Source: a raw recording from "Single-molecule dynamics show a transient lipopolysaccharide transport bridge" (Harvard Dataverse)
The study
The authors film single dye-labelled subunits (LptA, B, C, D or E) of the machine that carries LPS from the inner to the outer membrane of bacteria, inferred to be live Escherichia coli. Some strains carry arabinose-inducible LptC variants or an LptC-LptA fusion; others receive an LpxC inhibitor.

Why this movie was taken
It is one of several repeat recordings of the uninduced control (no arabinose) for the LptC-LptA fusion, to be compared with induced cells. Grey spots are labelled LptB, the cytoplasmic ATPase of the inner-membrane complex (identity inferred from strain numbers; tag and dye unknown). TIRF lights only the cell side next to the coverslip. Cell outlines are not shown. Single panel, 30.7 µm wide, 0.080 µm per pixel; 150 frames, 0.50 s apart, 0 to 74.8 s, the start of a 200 s recording. No stimulus during filming. The crop was chosen as spot-rich; smoothed, static background subtracted, fixed contrast, no bleach or drift correction. Spots may vanish by bleaching, blinking or leaving the lit zone; some may be dye on the glass. Brightness and spot counts cannot be compared between movies.

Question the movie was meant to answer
Without induction of the fusion, how do individual LptB spots behave over time: do they move or stay in place, and how long does each remain visible?

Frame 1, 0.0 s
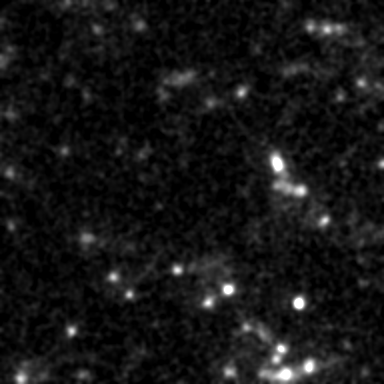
LptB is the cytoplasmic ATPase of the lipopolysaccharide exporter. In E. coli, other work shows that two LptB subunits power LptF and LptG, which pull LPS out of the inner membrane and push it onto LptC. From there LPS passes along periplasmic LptA to LptD/E in the outer membrane, which places it on the cell surface. LptB never enters the periplasm, so it reports on the bridge only indirectly: an inner-membrane complex free of the bridge should wander in the fluid membrane, whereas one tied through LptA to the nearly immobile outer-membrane LptD/E should hold still. Here the LptC-LptA fusion is not induced, so this recording gives LptB's baseline behaviour.

At the start, labelled LptB is present as sparse, compact spots of very unequal brightness, plus fainter bands. One row of spots spans about 3 µm, roughly a bacterium's length, so it probably marks several LptB complexes along one cell. The hazy bands could be LptB moving during the exposure, several overlapping molecules, or complexes slightly out of focus. The brightest spots may hold more than one dye, as an LptB dimer could, or may be dye stuck to the glass. One frame cannot separate tethered from mobile LptB; whether spots keep their place in coming frames will.

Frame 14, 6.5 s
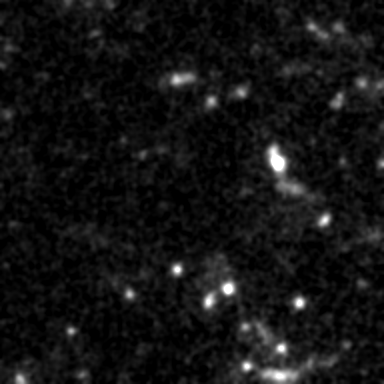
LptB now shows two behaviours: some complexes stay put while others roam within what are probably single cells. Several compact spots, including the isolated bright one and the pair in the lower middle, keep their places for all 6.5 s. A complex free in the inner membrane would be expected to wander visibly in that time, so these LptB molecules are probably held, perhaps through native LptC and LptA to LptD/E. Dye stuck to the glass would look equally still.

One LptB appears to go from roaming to held. In the band nearest the top centre, a peak slides about 0.6 µm along the band between 3.5 and 4.5 s, then stays compact and fixed to 6.5 s. Capture by a bridge would look like this, but the band's light also rises as the spot forms, so a dye newly lit there is possible.

In the row about 3 µm long, the spots regroup from second to second. In the band below the brightest spot, the peak moves from one end to the other by 2.0 s and then spreads out within the same short stretch, as confined mobile LptB would, although overlapping molecules that blink could contribute.

A few still spots fade without visibly moving away, probably by bleaching or blinking, so their disappearance does not show that the complex came apart.

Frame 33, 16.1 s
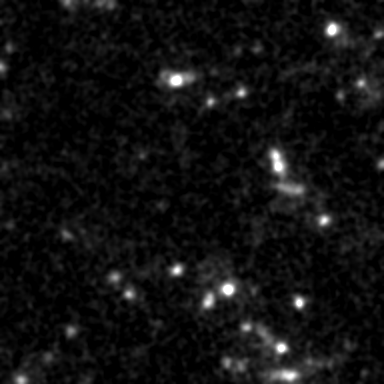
Some LptB appears to switch from roaming to held. In the shifting group of faint spots toward the upper right, light sharpens into one bright compact spot between 10.5 and 12.6 s and keeps its place to 16.1 s. The light in that group does not keep rising as the spot forms, so mobile LptB already in view probably stopped there, perhaps linked by native LptC and LptA. Unblinking or dye settling on the glass is less likely but not excluded. In the band nearest the top centre, the compact spot already in place at 6.5 s never leaves its site and brightens at about 11.5 to 12.0 s, as if a second dye joined it or lit up. Faint signal still flanks it, suggesting that mobile LptB remains in that cell.

The brightest object loses much of its light in a single step between 11.5 and 12.0 s. What disappears lies about 0.65 µm from the compact peak that remains, so it probably held at least two LptB sites, and one bleached or blinked off.

One of the lower-left pair, dark since about 6.5 s, returns at 14.6 s at the same place. Blinking of a held molecule explains this most simply, though a new LptB could have reached the same site. Many other still spots, including the lower-middle pair, have now held position for 16 s, whether in the envelope or on glass. The band below the brightest spot keeps reshaping within the same stretch, as confined LptB would.

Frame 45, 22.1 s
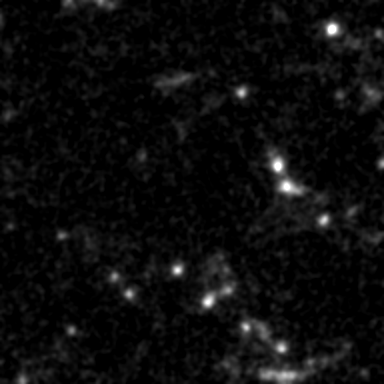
Held LptB disappears from view in place while mobile LptB keeps roaming beside it. In the band nearest the top centre, the still spot persists at 17.1 s and is gone by 18.1 s, leaving only the faint, shifting band. Release from a tether should return that light to the band, yet the band does not brighten. Bleaching or blinking is therefore the simpler reading, although one freed molecule's smeared light could be hard to detect. Two other still spots also vanish without a visible track, and one of the lower-middle pair loses most of its light between 20.1 and 21.1 s. These times measure dye visibility, not how long LptB stays bound.

Below the brightest spot, a peak shifts by somewhat under 1 µm over several seconds, sharpening at the near end of the neighbouring band. LptB there probably moves slowly or pauses, though blinking of overlapping molecules could mimic this. Light bridging the two from 17.1 s leaves it unclear whether they belong to separate cells.

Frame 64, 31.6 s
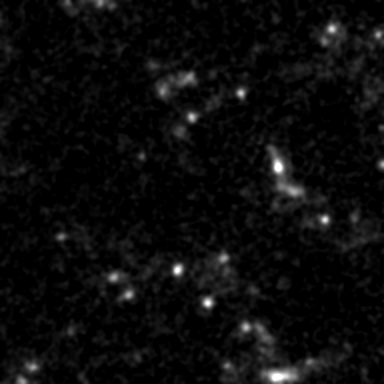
LptB is now lost from view in distinct steps, while mobile LptB keeps exploring its cells. The compact spot at the end of the lower-right curved band is gone by 22.6 s, yet the curved band persists, as confined mobile LptB would. Beside a still lower-middle spot, the partner that had dimmed lingers at its reduced level until 24.6 s and is gone by 25.1 s. Loss in two steps without movement fits two dyes bleaching in turn, as two labelled subunits of one LptB dimer would, though two unresolved complexes would look the same.

The bright upper-right spot is steady to about 30 s and by 31.6 s has lost roughly 40% of its light while the rest stays in place. Faint signal beside it was already present before the drop, so one dye bleaching next to mobile neighbours is simpler than partial release.

Below the band nearest the top centre, faint light condenses between 26 and 30.6 s and shifts about. At 31.1 s a compact spot stands about 1.1 µm away, and at 31.6 s weaker light again marks the first site. LptB may have paused and moved on, but both sites lit together make two molecules at least as likely.

A new compact spot appears at the lower left by 29.1 s, with no visible approach, and keeps its place. Arrival, unblinking or dye landing on glass are all possible.

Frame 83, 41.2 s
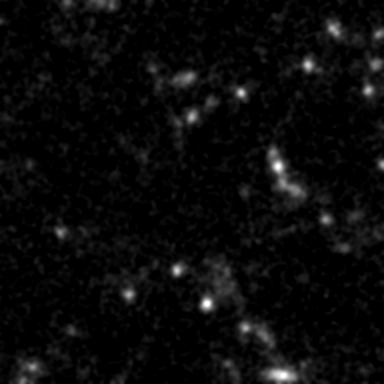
LptB continues to roam past held LptB inside what are probably the same cells. In the bright band, one compact peak keeps its place throughout while neighbouring light gathers about 1 µm away at one end (33.1 s), appears on its other side by 35.6 to 36.6 s, and returns weakly by 41.2 s. In the adjoining band below, light sharpens for about a second at 34.6 to 35.1 s and 38.7 to 39.2 s and then spreads again. Mobile LptB exploring a confined membrane and pausing briefly would do this, though blinking among overlapping molecules could contribute.

The peak seen below the top-centre band at 31.6 s now stays within about 0.4 µm for nearly 10 s. Fainter, shifting light about 1.1 µm away is lit at the same time in several frames, including 32.1 and 35.1 to 36.1 s, so at least two LptB molecules are present, one held and the other mobile or only intermittently visible. Close by, a still spot that had gone dark returns at about 32.6 s at its old place and about half its former brightness, as a blinking held molecule or a new LptB at the same site would.

One of the lower-left pair vanishes between 32.1 and 32.6 s without a visible track, as bleaching or blinking would produce. Near the upper right, a bright compact spot forms between 40.2 and 41.2 s where no light was seen before. LptB may have stopped there, but unblinking is equally possible.

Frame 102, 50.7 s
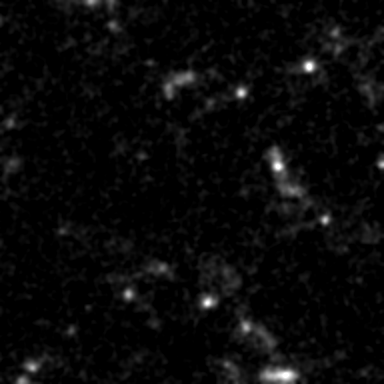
LptB is now held at two new sites near the upper right, while older held spots are lost from view. The bright spot that formed by 41.2 s reaches full brightness about a second later and does not move through 50.7 s. Near the right edge, a spot shifts about 0.3 µm between 41.2 and 43.7 s, then keeps its place until 50.2 s and blurs at 50.7 s. Slowing and then stopping is how capture by a bridge should look, though one dye among mobile neighbours could mimic it. The older upper-right spot, steady at its reduced level, loses its remaining light at 42.2 s in place, probably as its last dye bleached or blinked off.

The complex held below the top-centre band stays to 43.7 s and is gone by 44.7 s. From 45.7 to 49.7 s a spot wanders over about 1 µm roughly 1.3 µm away, where a second, fainter molecule was visible earlier. Release is possible, but bleaching of the held LptB beside a separate mobile one is at least as likely.

A still lower-middle spot loses nearly all its light in one step at 43.2 s. Weak light flickers about 0.5 µm from it between 44.2 and 46.2 s, and about 1.2 µm away at 50.7 s. This could be the released LptB, or mobile neighbours in the same cell. Within the bright band, LptB gathers at one end at 42.7 s and spreads by 44.2 s, while the central peak stays held.

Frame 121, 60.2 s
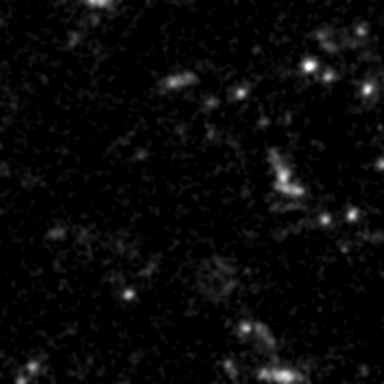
Sites holding LptB turn over, with some spots lost and others gained. In the band right of centre, a compact LptB peak keeps its place to 55.2 s and is gone by 56.2 s, while the band around it persists. The light of the whole band falls by nearly a third at that moment and does not recover over the next 3 s, so bleaching or blinking is simpler than release into the band. At 60.2 s a new peak stands about 0.9 µm along the same band and the band's light rises again, so a dye has probably become visible, by unblinking or by entering the lit zone, rather than band light simply gathering.

Near the right edge, the light that blurred at 50.7 s is compact again by 52.7 s, within about 0.2 µm of where it was held before. At 58.2 s two peaks about 0.7 µm apart are lit together, then one spot remains to 60.2 s. LptB is probably detained there again while a second molecule passes or blinks beside it.

A spot beside a long-lived still spot appears abruptly by 52.2 s and never moves, about 0.3 µm from where a dimmer spot had recently gone dark. Another forms about 1.5 µm from the brightest upper-right spot by 56.2 s. Unblinking, arrival or dye landing on glass are all possible. The remaining still lower-middle spot vanishes by 52.2 s without a track, most simply by bleaching.

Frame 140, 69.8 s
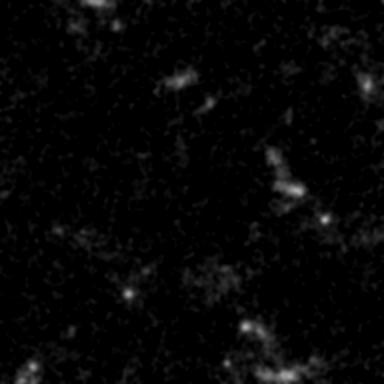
Several held LptB spots are now lost from view, each without a visible track. Below the band nearest the top centre, a still spot that has been steady since the start goes dark in one step between 62.2 and 62.8 s. The spot beside the brightest upper-right one is gone by 62.2 s, and the one beside the long-lived still spot fades from 61.7 s and is gone by 63.8 s. The brightest upper-right spot stays fixed to 67.8 s and is gone by 68.3 s. Bleaching or blinking is the simplest reading. A bright spot about 2.6 µm away at 68.3 s is probably not the lost complex, because LptB was already visible at that place at 65.3 to 66.3 s. Two others appear elsewhere with similar brevity, as brief pauses or blinking would produce.

In the band right of centre, light gathers at the upper end by 62.2 s and forms a bright compact spot there at 65.3 to 66.3 s. It weakens through 68.3 s and is diffuse at 69.8 s. LptB was probably detained there for a few seconds, but the band's light rose by about a quarter and then fell back, so a dye becoming visible and then lost fits as well as capture and release within the band.

Near the right edge, the held spot weakens after 64.3 s while faint light appears about 0.8 µm away. This could be partial release, or two molecules of which one dimmed. The lower-left still spot never moves.

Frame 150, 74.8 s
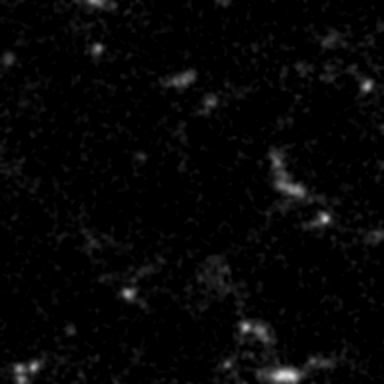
LptB ends the recording as it began, with roaming and held complexes side by side. In the band right of centre, light gathers at the upper end by 70.8 s, a bright peak stands about 1 µm along at 71.3 s, edges toward the bend by 72.3 s, then spreads by 73.8 s. The first peak is still there at 71.3 s, and the light of the whole band rises by over 40% and then falls back. A further LptB therefore probably became visible, by unblinking or entering the lit zone, moved slowly for about a second and was lost from view or blurred.

Near the right edge, LptB is compact at 70.8 s, stretched at 72.8 to 73.3 s and compact again in nearly the same place at 74.8 s. Loose detention would do this, as would a held molecule with a mobile neighbour passing beside it. In the bottom band, a streak gathers into one peak at 73.3 s that shifts about 0.6 µm in a second and divides again by 74.8 s, as roaming LptB would.

The lower-left and right-hand still spots, and the one at the near end of the curved band, hold position, in the envelope or on glass. Uninduced LptB thus shows both behaviours, though fading dye still hides how long its tethers last.

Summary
LptB is the cytoplasmic ATPase that powers LPS extraction from the inner membrane. From other work, LPS then crosses the periplasm through LptC and LptA to LptD/E, and outer-membrane proteins do not diffuse (PMC11912417), so a bridge should restrain LptB, while an unbridged complex should roam. Both behaviours run throughout. Compact spots hold position, several for tens of seconds, while hazy bands up to about 3 µm long reshape within fixed, cell-sized limits, as confined mobile LptB would. Some molecules probably switch. A peak in the band nearest the top centre slides about 0.6 µm and then stays fixed from 4.5 to 17.6 s, and faint upper-right spots sharpen into one at 10.5 to 12.6 s. Near the right edge, LptB shifts, stops by 43.7 s and stays to 50.2 s. Release is less well supported. Most held spots vanish in place, often within a second, and where this happens in a band its light falls rather than being returned, most simply by bleaching or blinking. Two spots return at their old sites after 8 to 12 s dark. At 74.8 s the bands and a few still spots remain.

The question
Partly answered. Without induction, some LptB stays in place and some moves; the 0.0, 16.1, 41.2, 60.2 and 74.8 s frames show both. The lower-left still spot, the one below the band right of centre and the one at the near end of the curved band are present in all five. The isolated bright spot lasts to 21.6 s, one below the top-centre band to 62 s, and a bright upper-right spot from about 41 to 68 s. Other spots stay compact for only one to several seconds, notably at 65 to 70 s. Visible lifetimes therefore range from about a second to more than 74.8 s, cut off by the end of the clip. They are not binding times, because bleaching, blinking and dye on glass are unresolved. One further uninduced recording and one induced recording also contain held spots beside hazy bands, so the effect of the fusion needs counted tracks rather than examples.

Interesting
1. The main bands outlast many still spots, and some brief peaks in the band right of centre add light to it (60.2, 65.3 and 71.3 s). LptB may be replenished from the unlit side of the cell, or dark dyes may recover. Moderately sure of the pattern, unsure of the cause. Test: vary laser power, and compare TIRF with whole-cell illumination.

2. LptB near the right edge is held, blurs and is held again within about 0.3 µm (43 to 74.8 s), and two other spots return at their old sites after long dark gaps. This could be repeated capture at a site rich in LptD/E, which other work finds in clusters (PMC11912417), or one held molecule blinking beside mobile neighbours. Low to moderate confidence. Test: two-colour imaging with LptD, faster tracking, and LptA depletion, which should abolish the true recaptures.

3. Two held spots lose their light in two steps without moving (a lower-middle one at 20 to 25 s, an upper-right one at 31.6 and 42.2 s). Both subunits of one LptB dimer may carry dye, though two overlapping complexes would look the same. Low to moderate confidence. Test: count bleaching steps in fixed cells against a one-dye control.

